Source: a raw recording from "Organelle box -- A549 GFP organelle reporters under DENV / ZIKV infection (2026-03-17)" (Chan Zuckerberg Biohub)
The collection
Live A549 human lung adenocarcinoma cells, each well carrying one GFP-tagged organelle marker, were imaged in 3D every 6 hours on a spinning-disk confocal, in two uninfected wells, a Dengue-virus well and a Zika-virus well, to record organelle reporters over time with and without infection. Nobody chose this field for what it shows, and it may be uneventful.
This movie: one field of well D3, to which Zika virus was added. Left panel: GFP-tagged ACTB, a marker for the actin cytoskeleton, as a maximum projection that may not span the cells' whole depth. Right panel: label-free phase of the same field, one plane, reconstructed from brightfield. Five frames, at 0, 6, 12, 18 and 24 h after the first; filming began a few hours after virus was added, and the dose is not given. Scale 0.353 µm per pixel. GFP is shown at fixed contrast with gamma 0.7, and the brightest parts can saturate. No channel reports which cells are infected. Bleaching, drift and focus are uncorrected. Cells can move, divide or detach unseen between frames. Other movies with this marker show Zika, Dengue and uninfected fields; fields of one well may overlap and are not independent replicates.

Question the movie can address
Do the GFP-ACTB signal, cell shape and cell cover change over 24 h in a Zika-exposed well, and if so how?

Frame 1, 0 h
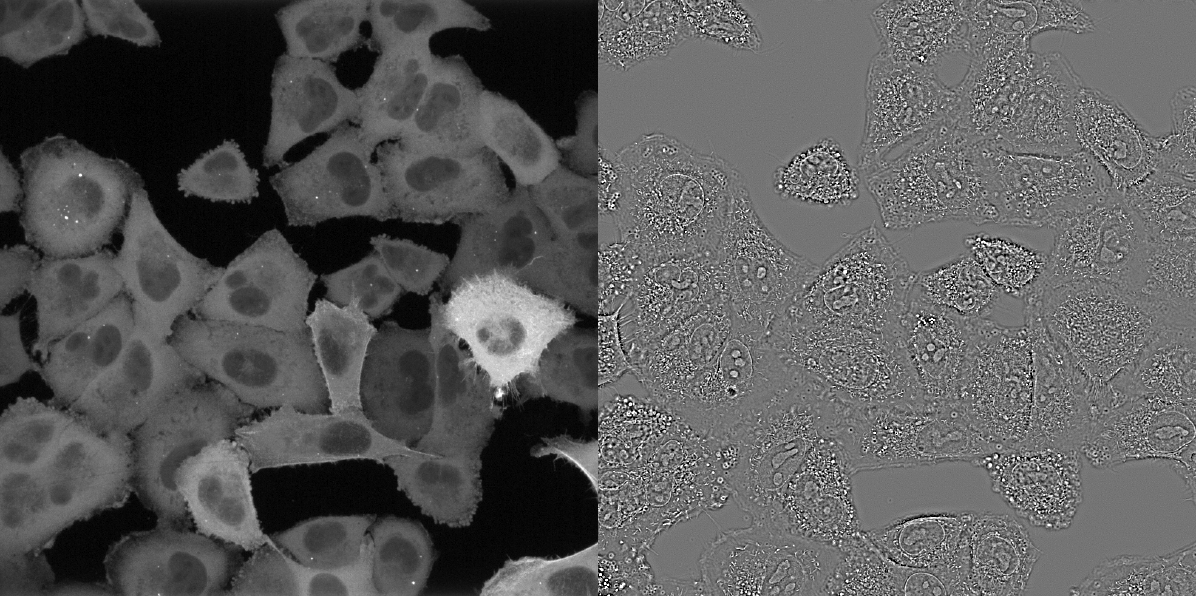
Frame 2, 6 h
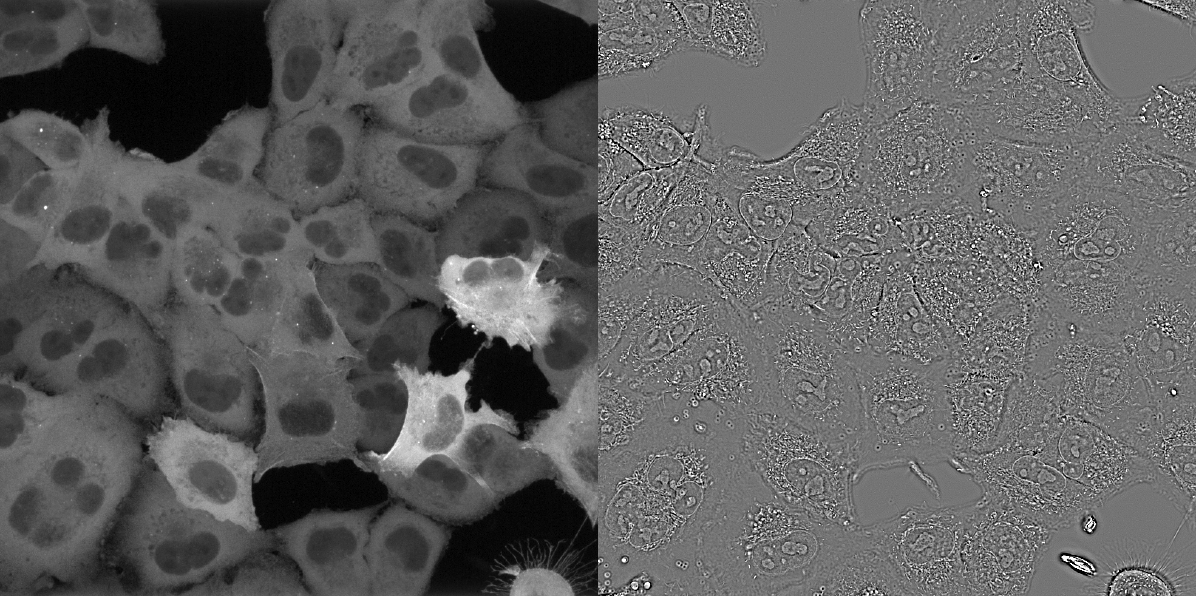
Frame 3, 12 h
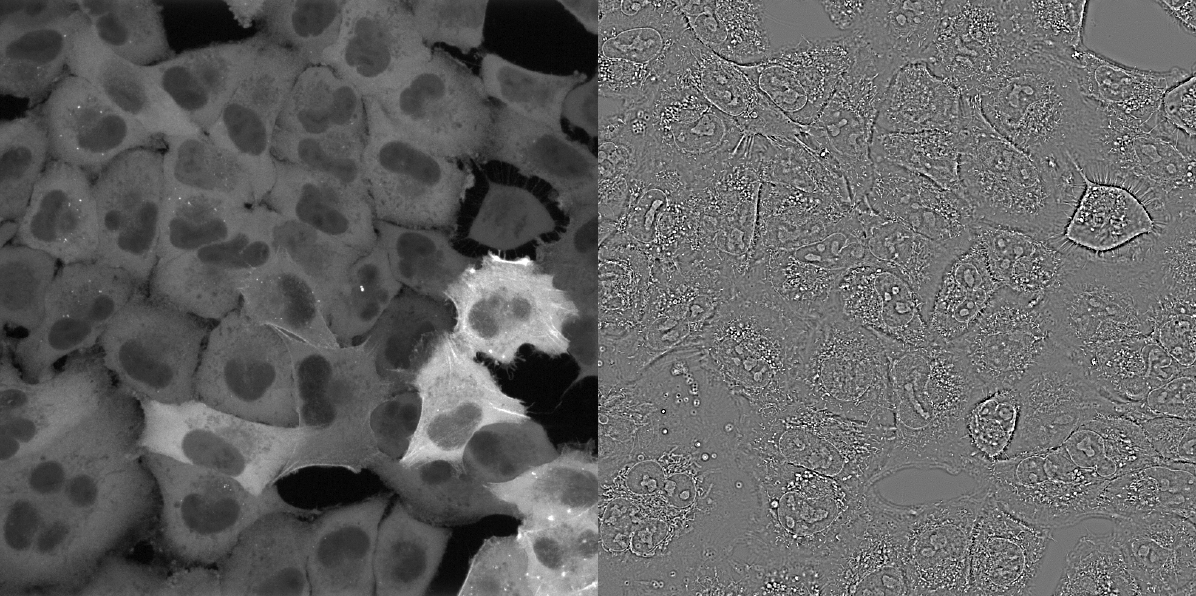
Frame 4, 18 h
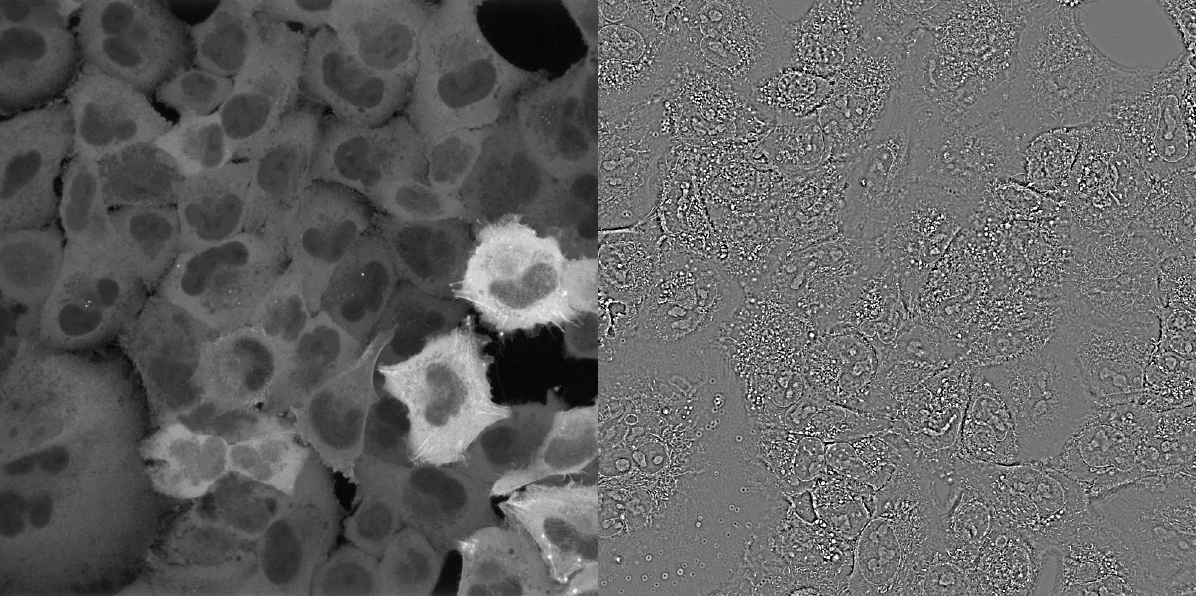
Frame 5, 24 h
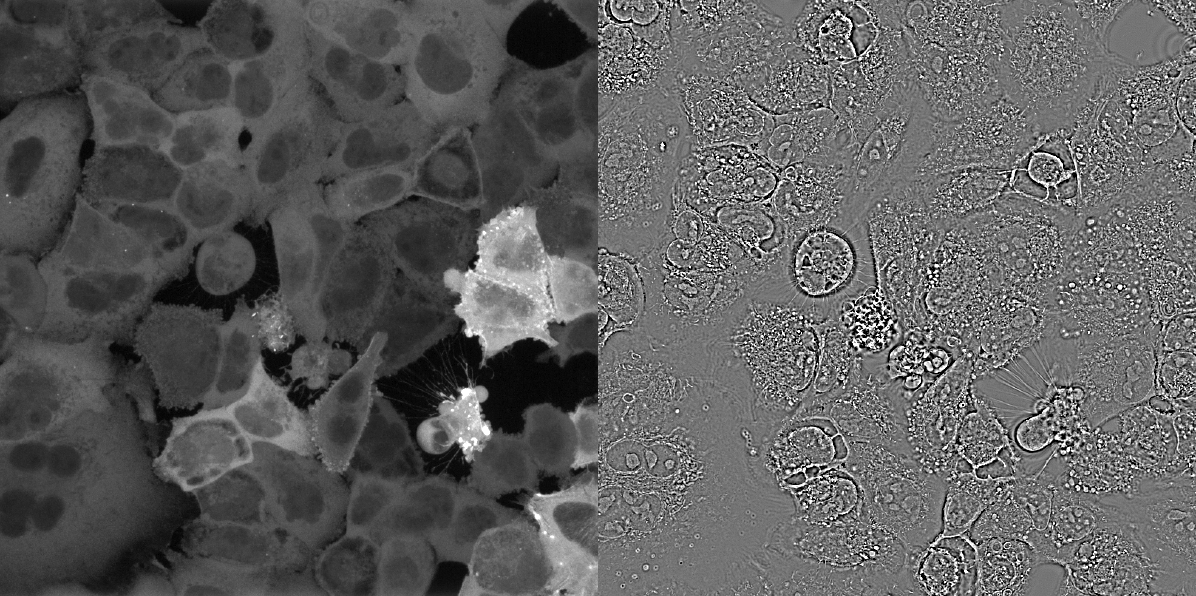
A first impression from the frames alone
Clear crescent and polygonal spaces, split by thin strands, surround a compact central body. Seen: at 24 h phase shows smooth, granule-free spaces between a compact central body and an outer polygonal outline, crossed by a few thin strands. In one brighter cell GFP-ACTB shows dark holes inside a continuous rim, so at least there the spaces appear to be intracellular. Known: Zika can cause ER-derived vacuolation and paraptosis-like death in other work. Inference: these could be giant ER vacuoles, but the concentric shape and strands would also fit fluid pockets opened between a contracting cell and its neighbours or overlapping cells. The projection cannot decide, and infection is unmarked.

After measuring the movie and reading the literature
Giant clear vacuoles appear in Zika-exposed lung cells
In a well given Zika virus, some lung cells develop very large clear compartments by 18-24 h beside a compact core of nucleus and granules, most likely the virus-induced vacuolation already described in other cell types; image tiles with such spaces made up 12 of 48 from three Zika fields and 0 of 32 from two uninfected fields.

What could not be tested comes first. No channel marks infected cells, ER, vacuole contents or outside fluid; there is one Zika well. Virus causation, ER origin and the mode of cell death are therefore inferences.

The observation itself holds. At 24 h six cells in this field carry clear, sharply walled spaces beside or around a compact granular body. At 18 h the same positions mostly held ordinary granular cells. In five of the six, GFP-ACTB is lower in the spaces than in the body; in cell D it is not.

To count without labels, I scored 96 shuffled tiles from six fields. Clear walled spaces were in 12 of 48 Zika tiles, 1 of 16 Dengue tiles and 0 of 32 uninfected tiles; with lenient scoring, 19, 2 and 0. The Zika fields are uneven: 7, 4 and 1 of 16. The masking was partial because I had seen the frames, and tiles are not independent. Cover at 24 h in the main field resembles the controls, though the controls began sparser.

Are the spaces inside cells? Three cells say so. In another Zika field a cell with open substrate along much of its margin holds two spaces within its own edge. In main cell C the holes lie inside a rim brighter than its dim neighbour. In the Dengue field a chain of holes lies inside a rim facing an empty gap. Elsewhere, pockets between cells or overlap remain possible, notably at D and at the 18 h pocket. A maximum projection can stack rims or hide holes, but cannot produce the matching phase walls; a single phase plane cannot show that a space is closed.

Other measures do not help. Two detectors failed, and wall length rises strongly in two Zika fields but not in the third or in Dengue.

The best explanation is giant cytoplasmic vacuolation accompanying virus exposure. The nearest paper I opened reports paraptosis-like vacuolation in Zika-infected myoblasts; another counts vacuoles in 88% of infected neural progenitors, and a review summarises their ER origin. The primary report could not be opened. Macropinocytic vacuoles would look alike here. What is left as new is the A549 setting and the layout: peripheral lobes, thin struts, a compact core and a spread actin-containing rim. That makes it a live example of a known effect. An ER-lumen marker, an outside dye and an infection stain, filmed every few minutes from 16 to 24 h in several wells, would settle it.

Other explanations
1. Fluid pockets between a contracting cell and neighbours, or overlapping cells (about 15% as the usual case). For: concentric shape, strands like retraction fibres, D without a GFP difference, the 18 h pocket at a junction. Against: the three cells above.
2. Macropinocytic or endolysosomal vacuoles (about 25%). For: large, clear, lobed. Against: only that ER origin is the published Zika finding; untested here.
3. Cell-in-cell (about 5%; B the best candidate). Against: lobed or one-sided spaces in several cells, and a nucleus with nucleoli in the core of the ZIKV_5 cells.
4. Density, culture age or a well effect (about 20%). For: one Zika well, two uninfected fields, and uninfected fields started sparser (GFP-dark fraction 0.56 and 0.45 v 0.28-0.36). Against: at 24 h that fraction is 0.07 in ZIKV_1 and 0.05-0.08 uninfected, and spaces occur in ZIKV_5 (0.145, inflated by GFP-negative cells).
5. Image formation. Maximum projection can hide holes and stack overlapping rims, but a dark hole means low signal at every imaged depth; it cannot make a matching phase wall. One phase plane cannot show closure above and below. Phase artefact <3%, since holes match in GFP in 5 of 6 cells. Five frames cannot exclude rapid earlier events.

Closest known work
Nearest opened: PMC7508361 (passages read), Zika-infected human myoblasts with paraptosis-like cytoplasmic vacuolation at 48 h. Same: vacuolation in Zika-exposed human cells. Differs: cell type, EM, no live layout.
PMC9555206 (passages read): 217 of 247 (88%) infected neural progenitors vacuole-positive; cites ER origin. Differs: neural cells, infection marked.
PMC6971992 (passages read): review summarising ER-derived vacuoles, PI3K/Akt dependence and paraptosis-like death.
Primary source, Monel et al. 2017, PMC5470047: tried, not in the open collection; known here only as cited, for HeLa, fibroblasts and astrocytes.
PMC7697661 (passages read): vacuoles in infected neural progenitors, mainly apoptosis.
PMC9431523 (passages read): Zika-infected A549; impedance falls from about 24 h with rounding; returned passages do not mention vacuoles.
PMC9640912 (opened): live ER reporter in Dengue; no text match for vacuole, A549 or dilation.
PMC11542918 (passages read): giant macropinocytosis-like vacuole in detached, actin-disrupted cells; model for rival 2, no virus.
Left as new: the A549 setting and the peripheral, lobed layout around a compact core; not found in two targeted searches.

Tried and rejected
Two closed-space detectors failed positive controls and are discarded. Wall length is not used as support: it also marks round cells and debris and misses the Dengue cell. Cell D's GFP values did not match the holes. Small round dark droplets in a Dengue-field cell near (150,460) look different and were not counted. The 18 h pocket is undecided.

